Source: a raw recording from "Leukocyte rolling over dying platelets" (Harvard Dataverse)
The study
Leukocytes are perfused over dying or healthy platelet monolayers at different shear rates, to assess binding kinetics and interaction strength.

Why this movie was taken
It is one recording of a collection, and the only one listed from channel flow2 (300 µm wide, shear rate 100 per second from the file name). The platelets are probably the dying condition, inferred only from an annexin still taken in this channel 4 min earlier; the archive does not state it. Species, leukocyte subtype and platelet treatment are unknown. Notes list 100 µg/ml fibrinogen, presumably the coating. Single-panel DIC transmitted light, no fluorescence: large round cells are leukocytes, small bodies on the surface are platelets (inferred from size). Flow runs bottom to top (inferred). 40x objective, 0.324 µm per pixel, field 218 x 166 µm. 301 frames, 0 to 299.4 s, 1 s apart (0.4 s after the first). Exposure is 80 ms, so free-flowing cells can appear as streaks. Time of flow onset is unknown. The brighter first frame, whole-field brightness shifts, clipped highlights and a blank dropped frame at about 99 s are artefacts. All frames kept, downscaled, one fixed contrast.

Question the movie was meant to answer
How do leukocytes interact with the platelet-covered surface under flow at this shear rate, and how does each cell's position change over time?

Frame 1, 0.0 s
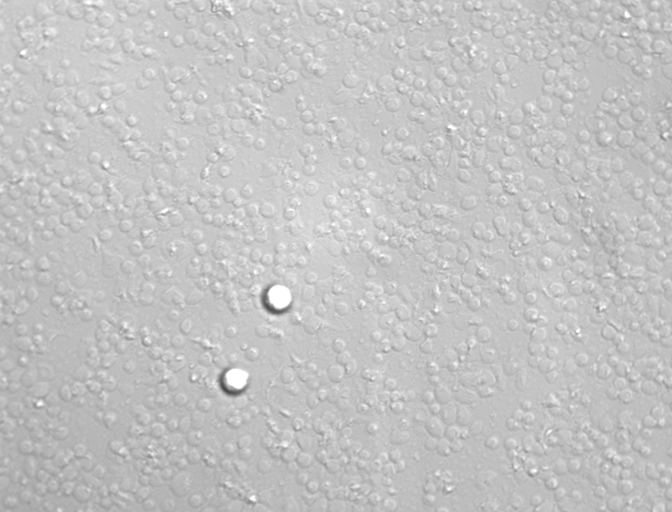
Platelets have settled and spread on what is presumably a fibrinogen coat, forming the reactive floor over which leukocytes will be perfused. Most are flat discs about 3 to 5 µm across, many with a thicker centre; some lie in irregular clumps, and bare patches remain, so the layer is dense but not continuous. Fibrinogen normally holds platelets through integrin αIIbβ3. In other work, activated platelets display P-selectin, which catches PSGL-1 on leukocytes in brief bonds that support rolling; leukocyte Mac-1 can then bind platelet GPIb or fibrinogen and arrest the cell. Dying platelets also expose phosphatidylserine, but DIC cannot show that, or confirm that these are dying.

The experiment tests whether such bonds withstand drag at 100 per second, a low, vein-like shear, by following each cell's position.

Two leukocytes, each roughly 8 to 9 µm wide, are present now. Both are round and compact, with no sign of spreading. A cell carried freely just above the surface at this shear should move well over 10 µm during the 80 ms exposure and smear, yet both are sharp. They are therefore probably slowed or held by platelets, unless flow has not begun; one frame cannot separate rolling from arrest.

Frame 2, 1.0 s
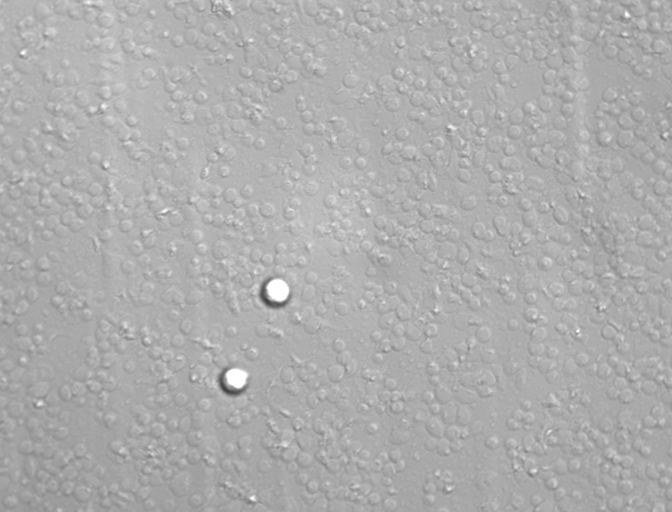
The two leukocytes are held differently. The one farther downstream creeps about 2 µm along the flow axis, while the other keeps its place among the same platelets. Flow is clearly running: faint, cell-wide streaks along this axis, some at least 60 µm long, are probably leukocytes passing higher in the stream during the 80 ms exposure. This rules out the earlier possibility that flow had not begun.

The creeping cell covers roughly 2 to 5 µm/s, depending on whether this first interval is 1 s as labelled or 0.4 s as recorded. A free cell of this size near the wall should travel a few hundred µm/s, so platelet bonds are probably taking most of the drag. This fits rolling, with bonds breaking at the upstream edge as new ones form ahead, perhaps P-selectin with PSGL-1, though rotation is not resolved. The stationary cell may be integrin-arrested or only pausing between steps. Both cells stay round, and the platelets stay in place.

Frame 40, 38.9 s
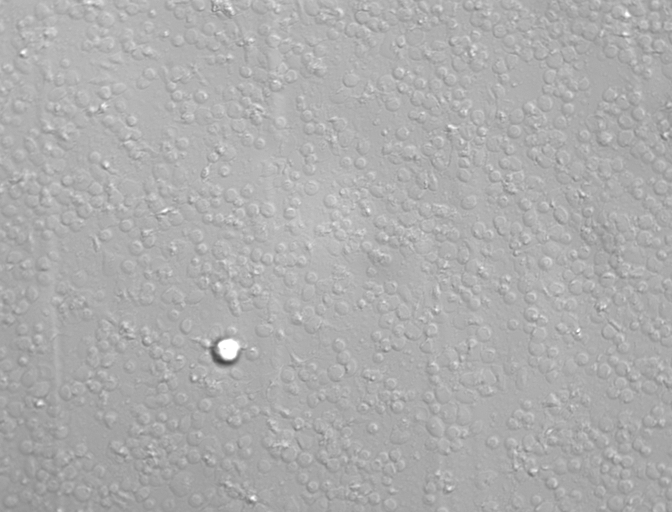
The two leukocytes now show clearly different strengths of interaction. The downstream cell keeps moving in uneven steps: it covers about 60 µm along the flow axis by 7 s, with 26 µm of that in a single second, almost stops for a second near 8–9 s, and has left the field by 12 s. Even its longest step is far below free-flow speed averaged over the second, so its bonds brake it repeatedly without holding it, as expected of short-lived selectin-type bonds.

The other leukocyte holds its place for about 20 s, so its bonds resist the drag. It grows a blunt point on its downstream flank, already present by 9 s, then shifts about 10 µm, mostly downstream and slightly sideways. It averages 0.6–0.8 µm/s at first, then almost stops beside a small platelet clump, rounder again. Its earlier arrest was therefore temporary. The point may be a pseudopod or an attached platelet. Because the cell veers away from it, slow drag-driven slippage with bond turnover seems likelier than directed crawling, though active motility may contribute.

Streaks continue overhead, and the platelet layer stays anchored.

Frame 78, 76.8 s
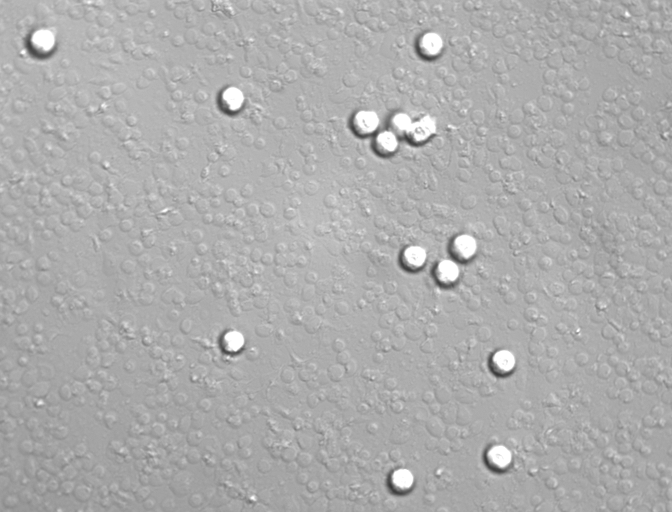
A wave of leukocytes now reaches the platelets, and most roll. From about 52 s they enter from upstream, several in a loose group, raising the count from one to about 14. Averaged over several seconds most advance 2–6 µm/s, far below free-flow speed, but individual steps reach 20–26 µm in a second, so their bonds break and reform under drag.

Capture also happens well inside the field. At 57.9 s a newcomer appears, smeared by motion, about 30 µm straight downstream of the long-held leukocyte, and within a second slows to 1–2 µm/s; another lands about 80 µm inside at 58.9 s, far from any cell. At 66.9–67.9 s newcomers appear just ahead of the leading roller. Capture through an adherent leukocyte (L-selectin with PSGL-1 in other work) could explain the aligned landings, but no first contact is seen and the isolated landing needs no partner. A burst in cell supply probably explains the wave better than a change in the anchored platelets.

The earlier leukocyte shifts only about 3 µm more, mostly by 45 s, then holds as the others pass. Rolling and firm arrest thus coexist at one shear.

Downstream, an irregular body, perhaps a leukocyte carrying platelets, is nearly stationary from about 69 s, and rollers bunch against it, so it may obstruct them.

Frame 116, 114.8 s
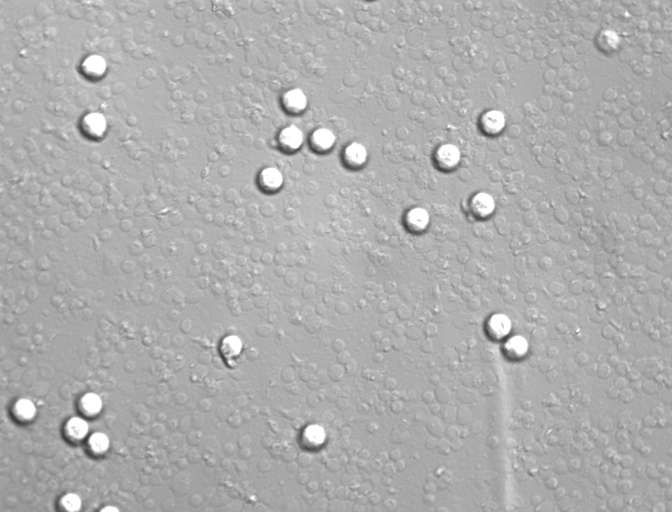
Leukocyte supply stays high, and rolling remains the main interaction: the count rises from about 14 to just over 20. Rolling is uneven, though. After about 108 s, several central cells advance 3–4 µm/s, while others, including a downstream pair, slow below 1 µm/s. Because they share the same flow, local bond number or strength probably differs. Faster cells catch slower ones, forming groups; this does not require leukocyte–leukocyte adhesion. The irregular downstream body left its spot between 83 and 90 s, so its hold was temporary.

The long-held leukocyte shifts by about 1 µm, and against the flow, while from about 90 s it shows a hooked, upstream process up to 6 µm long. A tether merely stretched by drag would let the cell slip downstream, so the cell is probably pulling on an anchored protrusion, although elastic recoil or an attached platelet could contribute.

A paler, granular leukocyte apparently moves at 9–10 µm/s, then slows to about 1 µm/s. It may be damaged, yet it still binds.

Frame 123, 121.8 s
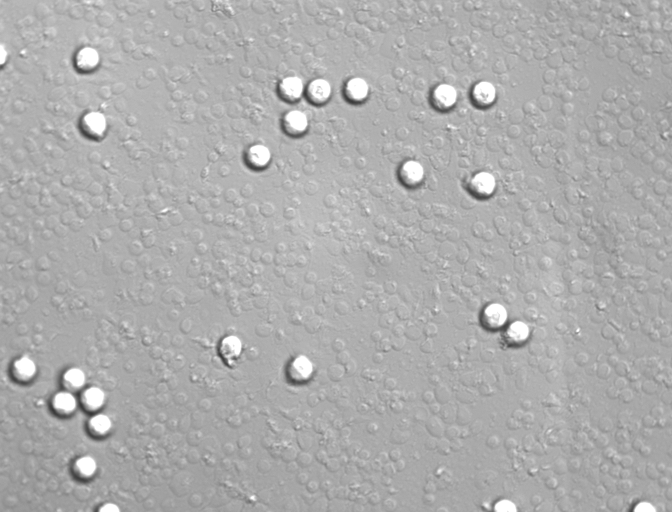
Rolling leukocytes advance in steps, with fast moves separated by near-stops. One central cell jumps about 8 µm in 1 s, then slows to about 1 µm/s on meeting a slower neighbour. Another moves nearly 10 µm in a second, slows to 1–2 µm/s, jumps about 6 µm, then pauses. Neighbours barely move during these jumps, so a flow pulse alone cannot explain them. More likely, the few load-bearing bonds fail in bursts and the cell lurches until it meets enough new platelet ligands. One roller looks elongated at 116.8 s and round a second later: motion during the exposure or stretching by drag.

The trailing cell of the downstream pair stays put for 7 s, a second firm hold beside the long-held leukocyte, which also remains with its upstream process. By contrast, the pale, granular cell leaves by 116.8 s, so its slowing was brief.

Supply continues, raising the count to about 25. A fast arrival joins the upstream group between 119.8 and 120.8 s.

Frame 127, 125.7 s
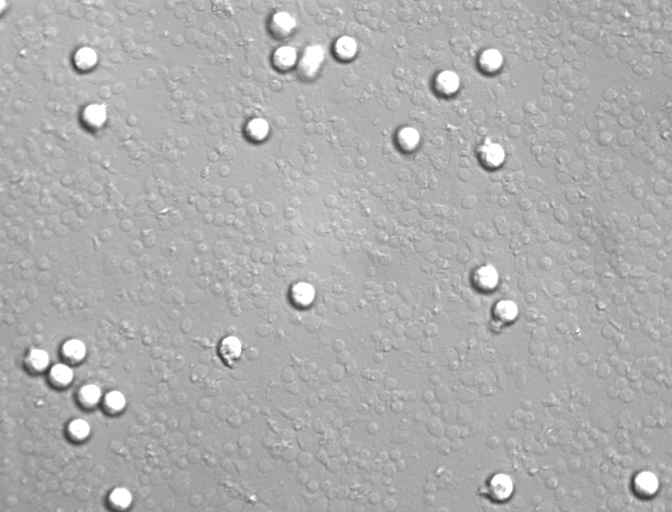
The rolling leukocytes keep lurching, and a crowded downstream trio now lets go almost together. Three touching cells bunch by 124.8 s, then advance about 16, 12 and 6 µm in the next second. One is smeared by roughly 3 µm during its 80 ms exposure, implying brief motion near 40 µm/s. Such a slip fits sudden loss of load-bearing bonds. Contact may have triggered the joint release, but a flow pulse is unlikely: the upstream group barely moves in that second, and a central roller nearly stops after jumping about 12 µm.

Another roller gives the first hint of rotation: its small projection shifts from its flank to its downstream side as the cell travels about 9 µm. This favours rolling over sliding, although the projection could have changed shape.

The long-held leukocyte remains anchored. The count stays at about 25, so these slips were recaptured within the field rather than ending in detachment.

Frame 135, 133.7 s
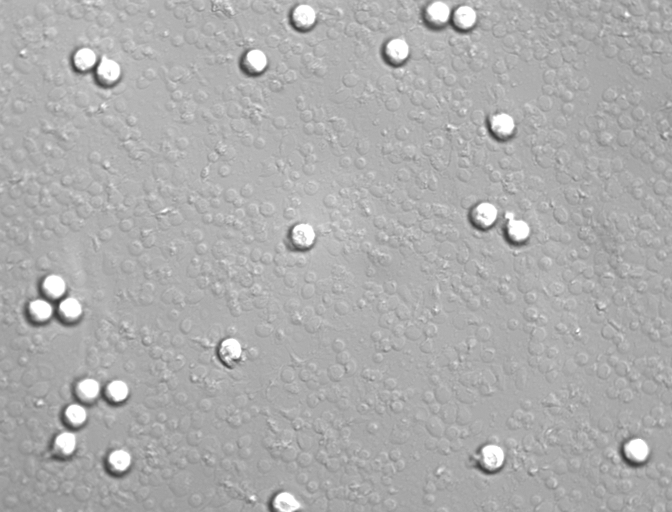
Many rolling leukocytes slip in the same second, the best sign so far of a brief flow fluctuation. Between 128.7 and 129.7 s about half of them, spread across the field, advance more than 3 µm, up to 9 µm, more than independent slips should produce, while the two firmly held cells do not move. A small rise in drag would free the weaker platelet bonds and spare the stronger ones.

Contact between leukocytes does not by itself break their hold on the platelets. One firmly held downstream cell keeps its place while a neighbour rolls about 15 µm, touches it and shifts around its flank. Upstream, three cells advance as a tight triangle at about 2 µm/s; weak cell–cell bonds or shared flow could explain this.

Rotation gains support: one roller's projection passes from its upstream to its downstream side over roughly 14 µm, near the half-turn expected for its size.

At 129.7 s two cells sit where one was held; one then leaps about 36 µm in a second, probably a loosely bound newcomer passing a slower cell. The long-held leukocyte's body moves about 1 µm upstream as its process shortens, so it is probably being drawn toward an anchored tip by contraction or recoil. Two of the released trio exit downstream, and the count settles near 23, so arrivals roughly balance exits.

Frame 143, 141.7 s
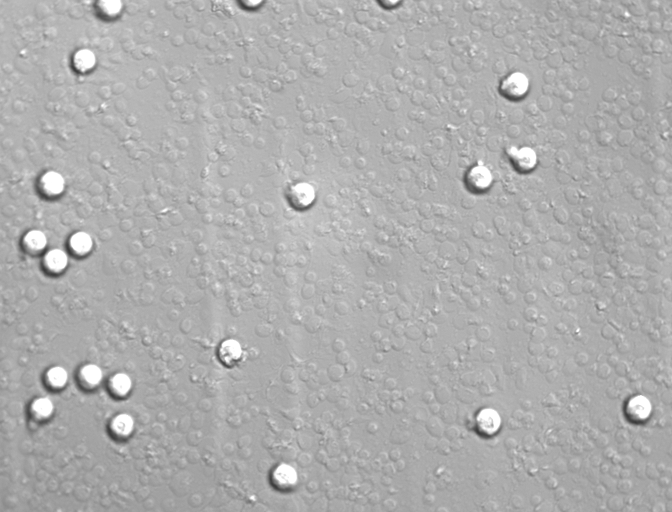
The rolling leukocytes separate according to how firmly each is held, so touching groups come apart and trailing cells pass slower ones. The upstream triangle becomes a diagonal row within 1 s. Its trailing cell then swings around a neighbour, covering about 19 µm in 7 s against roughly 5 µm for the others, and a gap opens. This argues against strong leukocyte–leukocyte bonds. In the group behind, two cells shift sideways around a slower leader, as expected when drag pushes cells past an obstacle.

Rotation gains its best evidence: one roller's projection moves from its downstream to its upstream side over about 13 µm, then back after another 10 µm, close to one full turn for a cell this size.

The long-held leukocyte and the held downstream cell stay put while a neighbour rolls past the latter. Only one newcomer appears, beside the former triangle by 136.7 s, and soon slows below 1 µm/s. Three cells exit, so the count falls to 21: capture no longer matches loss, although streaks still pass overhead.

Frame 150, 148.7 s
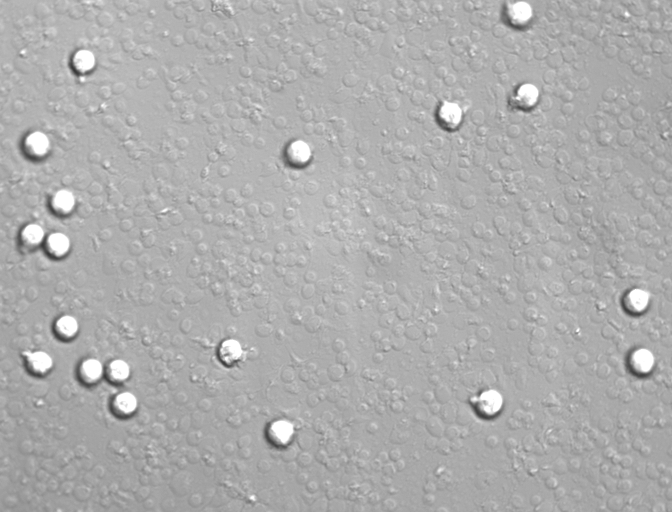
The rolling leukocytes keep slipping independently as their platelet bonds fail at different moments. Between 145.7 and 146.7 s, one member of the former triangle lurches about 8 µm and a cell near the downstream edge about 10 µm, while touching or nearby cells barely move. Both then slow to about 1 µm/s, so bonds probably re-formed, though the downstream cell soon slips again. One knobbed cell creeps for 5 s, then advances about 15 µm in 2 s as its knob swings from downstream to upstream, close to the half-turn expected for rolling.

In the upstream group, one cell jumps about 8 µm and turns teardrop-shaped, with a point to its side and later a knob facing downstream. A stretched tether or an attached, pivoting platelet could explain this.

A newcomer appears, elongated, at 146.7 s, about 20 µm downstream of a roller, and slows below 2 µm/s within 2 s. Capture via that roller is possible, but no contact was seen. Three exits against this one capture lower the count to 19; the long-held and downstream-held cells stay anchored.

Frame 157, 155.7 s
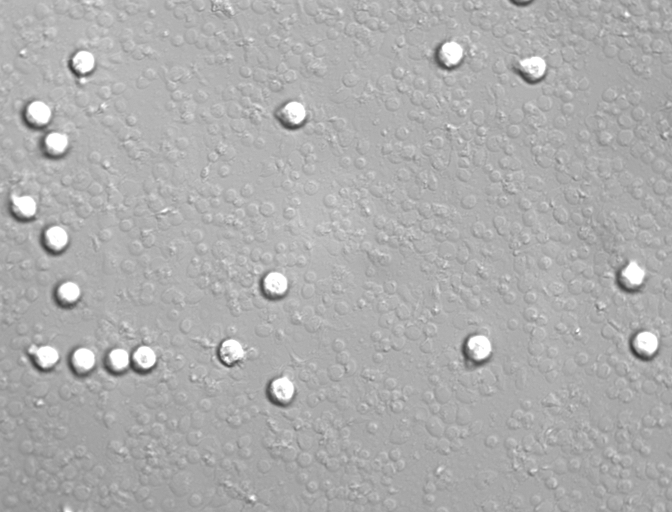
Rolling leukocytes now get past stronger-held neighbours by moving around them. The rear cell of the upstream group stays put behind a touching pair until 151.7 s, then slips sideways around one member and advances about 3–4 µm/s, ending level with it in a four-cell row across the flow. The pair creeps only about 0.5 µm/s and a gap opens between its members, again arguing against strong leukocyte–leukocyte bonds. Drag on a cell pivoting past an obstacle explains this without directed crawling.

Bond failure remains unsynchronised. From 154.7 to 155.7 s two rollers jump about 7 µm each, one closing on the cell ahead, while others creep. Another waits about 3 s, then slips roughly 7 µm and turns angular, perhaps from tethers or attached platelets.

A newcomer appears at 154.7 s, over 50 µm inside the field, and is already slowed to about 5 µm/s. Capture from the stream is likely; the nearest leukocyte is about 20 µm away, so help from it is unproven. One cell is nearly out, so gain and loss roughly balance. Both held cells stay anchored.

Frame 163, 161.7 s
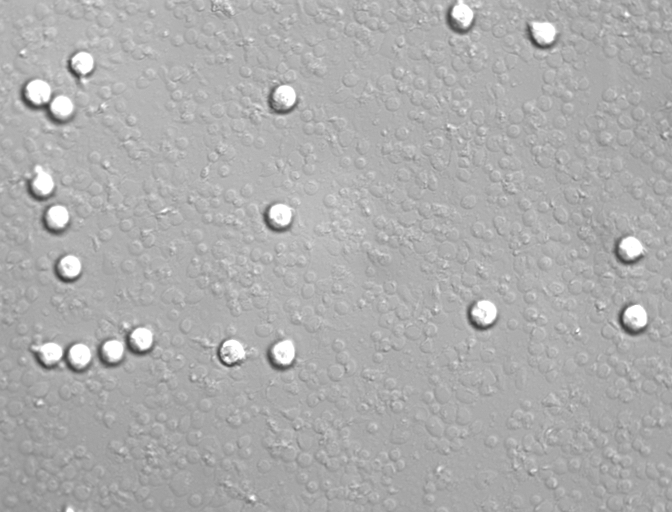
The leukocytes still roll in bursts, and most releases look independent. Between 158.7 and 159.7 s, two widely separated rollers each jump about 6–7 µm and a third about 4 µm, while several others move less than 1 µm; with cells slipping this often, such overlap is expected by chance and needs no flow fluctuation. Other slips fall at different times: a central roller covers about 14 µm from 156.7 to 158.7 s, then slows to about 2 µm/s, probably as platelet bonds re-form.

Behind the held downstream cell, a leukocyte closes on a paused neighbour; between 159.7 and 160.7 s it swings around that cell's flank as both advance, so contact may have aided release. The four-cell row becomes diagonal as one end cell moves 6 µm and the others about 2–3 µm.

Both held cells stay anchored. The downstream one now bears a short, crooked process on its upstream side, perhaps a pseudopod or an attached platelet. One roller exits and none is captured, leaving 19. A streak about 100 µm long implies roughly 1.1 mm/s, hence a cell perhaps 11 µm above the surface, probably beyond the platelets' reach.

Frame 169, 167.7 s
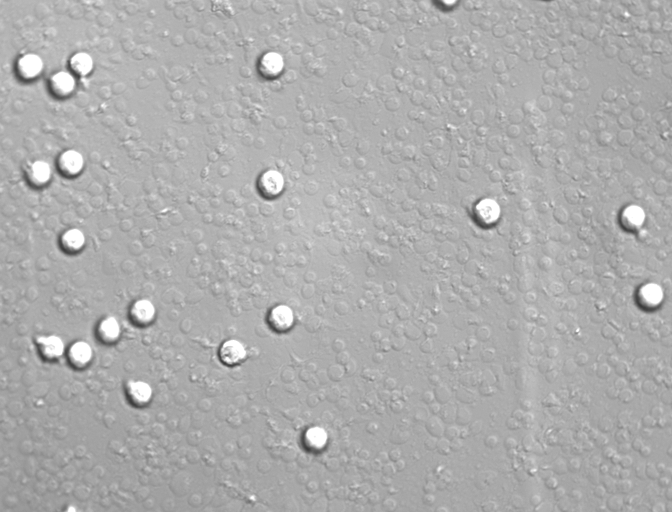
The rolling leukocytes keep alternating holds with slips, and two newcomers show this stop-and-go behaviour near the upstream edge. Both appear at 162.7 s. One pauses for 2 s, then jumps about 7 and 10 µm with a near-stop between; the other advances 5–7 µm/s before slowing to about 1–2 µm/s. Their platelet bonds probably fail and re-form as in established rollers.

One roller covers about 33 µm, including 13 µm in one second. Another holds for 4 s, then slips about 7 µm, largely sideways, possibly pivoting on an off-axis bond. Both newcomers' coincident slips with the 13 µm jump could reflect a flow fluctuation, but many cells barely move.

A trailing cell slips around a slower neighbour and passes it. Another slides against the held downstream cell without dislodging it; the long-held leukocyte also stays anchored. A third carries an upstream knob for 5 s while travelling about 8 µm, perhaps a tether or attached platelet. Two cells are leaving, so capture roughly balances loss.

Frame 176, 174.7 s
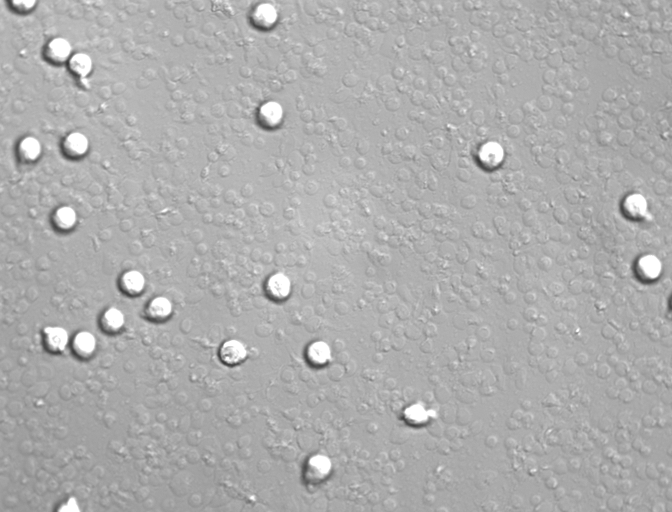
Several rolling leukocytes lurch together in the last second: seven well-separated cells advance about 5–8 µm, while the upstream cluster and both anchored cells barely move. A small flow rise would break weaker platelet bonds first, but because each roller slips this far roughly once in every eight seconds, about this many independent releases should occasionally coincide, so a shared cause is not established.

Bond failure at other times is still local. The cluster's trailing cell creeps until 172.7 s, then appears to slip about 15 µm diagonally past its neighbours, smeared by its motion, and slows to about 6 µm/s. Its replacement by a freshly captured cell cannot be excluded.

Two newcomers enter upstream. One stays at the edge for about 2 s, then leaps about 29 µm in that last second and looks stretched across the flow with a side knob, perhaps a tether or attached platelet. The other rolls 5–8 µm/s. A roller also works its way past an anchored cell without freeing it. Including partial cells, the count is about 23, so entry now exceeds loss.

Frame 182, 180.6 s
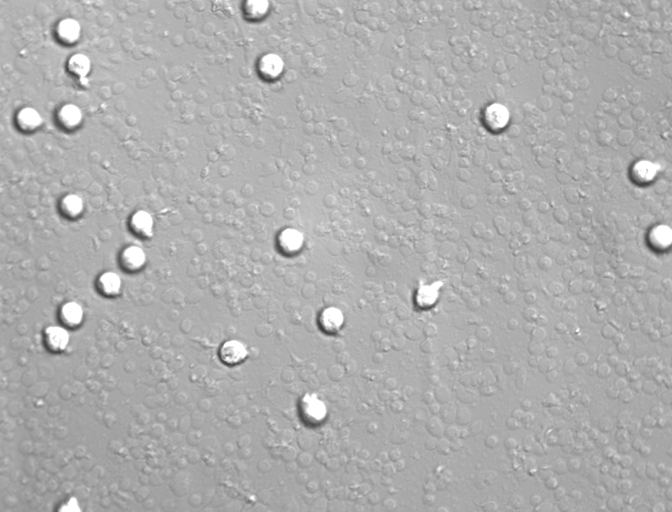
Leukocyte releases overlap in time but mostly look independent, since each second frees a different few cells. Between 176.6 and 177.6 s, five of 21 slip 5 µm or more; between 178.6 and 179.6 s, four others move about 4–8 µm while many scarcely move. Independent bond failures at the prevailing rate would give such numbers, so the state of each cell's platelet bonds probably decides which one yields.

The stretched newcomer shows the extremes, leaping about 28 µm between 176.6 and 177.6 s and then stopping almost completely for 3 s. Its projections now point downstream, so they cannot be restraining tethers; attached platelets or deformation are likelier.

In the upstream cluster, one cell passes its neighbour, then swings about 12 µm into the space just downstream of it. Its knob goes from downstream to upstream over roughly a half-turn's travel, supporting rolling. A brief cell–cell bond or off-axis platelet bond could steer it.

The anchored cells hold, as does the cluster's rearmost cell; the downstream-held one keeps a crooked upstream process about 3–4 µm long. Exits without new captures lower the count to 21.

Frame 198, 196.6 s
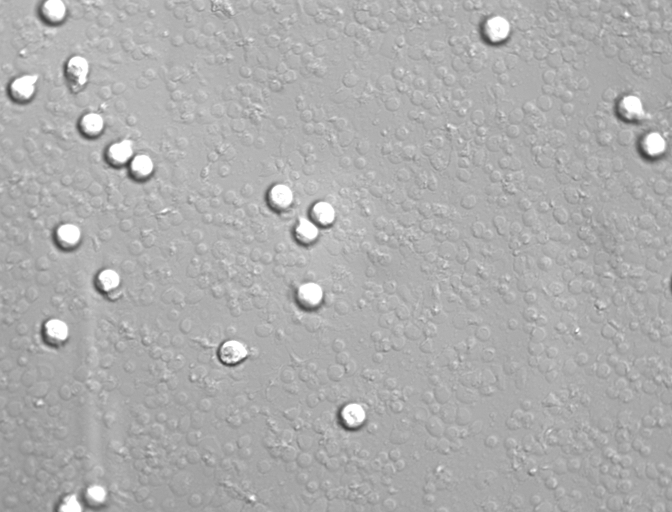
Firm arrest is becoming more common among the leukocytes, while the rest keep rolling. One member of the former upstream cluster shifts only about 1 µm in 16 s, even when its partner slips away (about 16 µm from 185.6 to 188.6 s) and another roller touches and passes it. From 188.6 s it shows a translucent flap on its upstream side, possibly an attached platelet or membrane pulled out under drag. Farther downstream, a second cell nearly stops after 188.6 s, and the slipped partner slows to 1–2 µm/s against it. A cell at the upstream edge also keeps its place throughout. Integrin bonds may have reinforced these holds. The long-held leukocyte stays fixed.

The downstream-held leukocyte does more than hold: it elongates along the flow, its granular upstream side lengthens, and its rounded downstream end moves about 1 µm upstream. Drag would push that end the other way, so the cell is probably polarising and pulling itself against the flow through adhesions at its upstream front.

The stretched newcomer remains weakly bound: after 5 s at about 1 µm/s it covers 30 µm in 3 s, and it has left by 196.6 s.

By 193.6 s a newcomer touches a mid-field roller; leukocyte-assisted capture is possible, but the contact that began it was not seen. Entries and exits balance, at about 21 cells.

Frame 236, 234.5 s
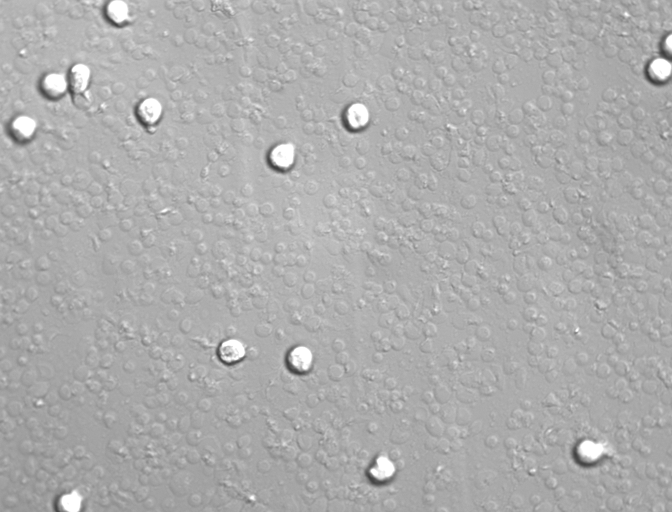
Leukocyte loss now outpaces capture: rollers keep leaving downstream while only a few new cells appear upstream, cutting the count from 21 to 14. The survivors still slow to about 1–3 µm/s and streaks still pass overhead, so a thinner cell supply is likelier than loss of platelet adhesiveness, though capture efficiency was not measured.

The downstream-held leukocyte keeps moving against the flow, by a further 2–3 µm, with a narrow, rounded downstream end and a thin, translucent, ruffled sheet spread on its upstream side. A steady advance of about 3–4 µm/min behind such a sheet suggests active crawling, probably on integrins; elastic recoil should be faster and fade. Neutrophils crawl on thrombi at about 1.5 µm/min on average (PMC10443630), and upstream crawling is known for T cells on ICAM-1 (PMC10651737), but this cell's type and ligand are unknown.

Arrest proves reversible in others. The flap-bearing leukocyte lets go between 202.6 and 209.6 s, its projection swinging downstream as it advances about 9 µm, consistent with rolling. A mid-field cell holds for about 30 s, then slips roughly 12 µm. Conversely, one of the paired rollers stops after about 215 s with a small upstream point, perhaps a tether or attached platelet. The long-held leukocyte stays put.

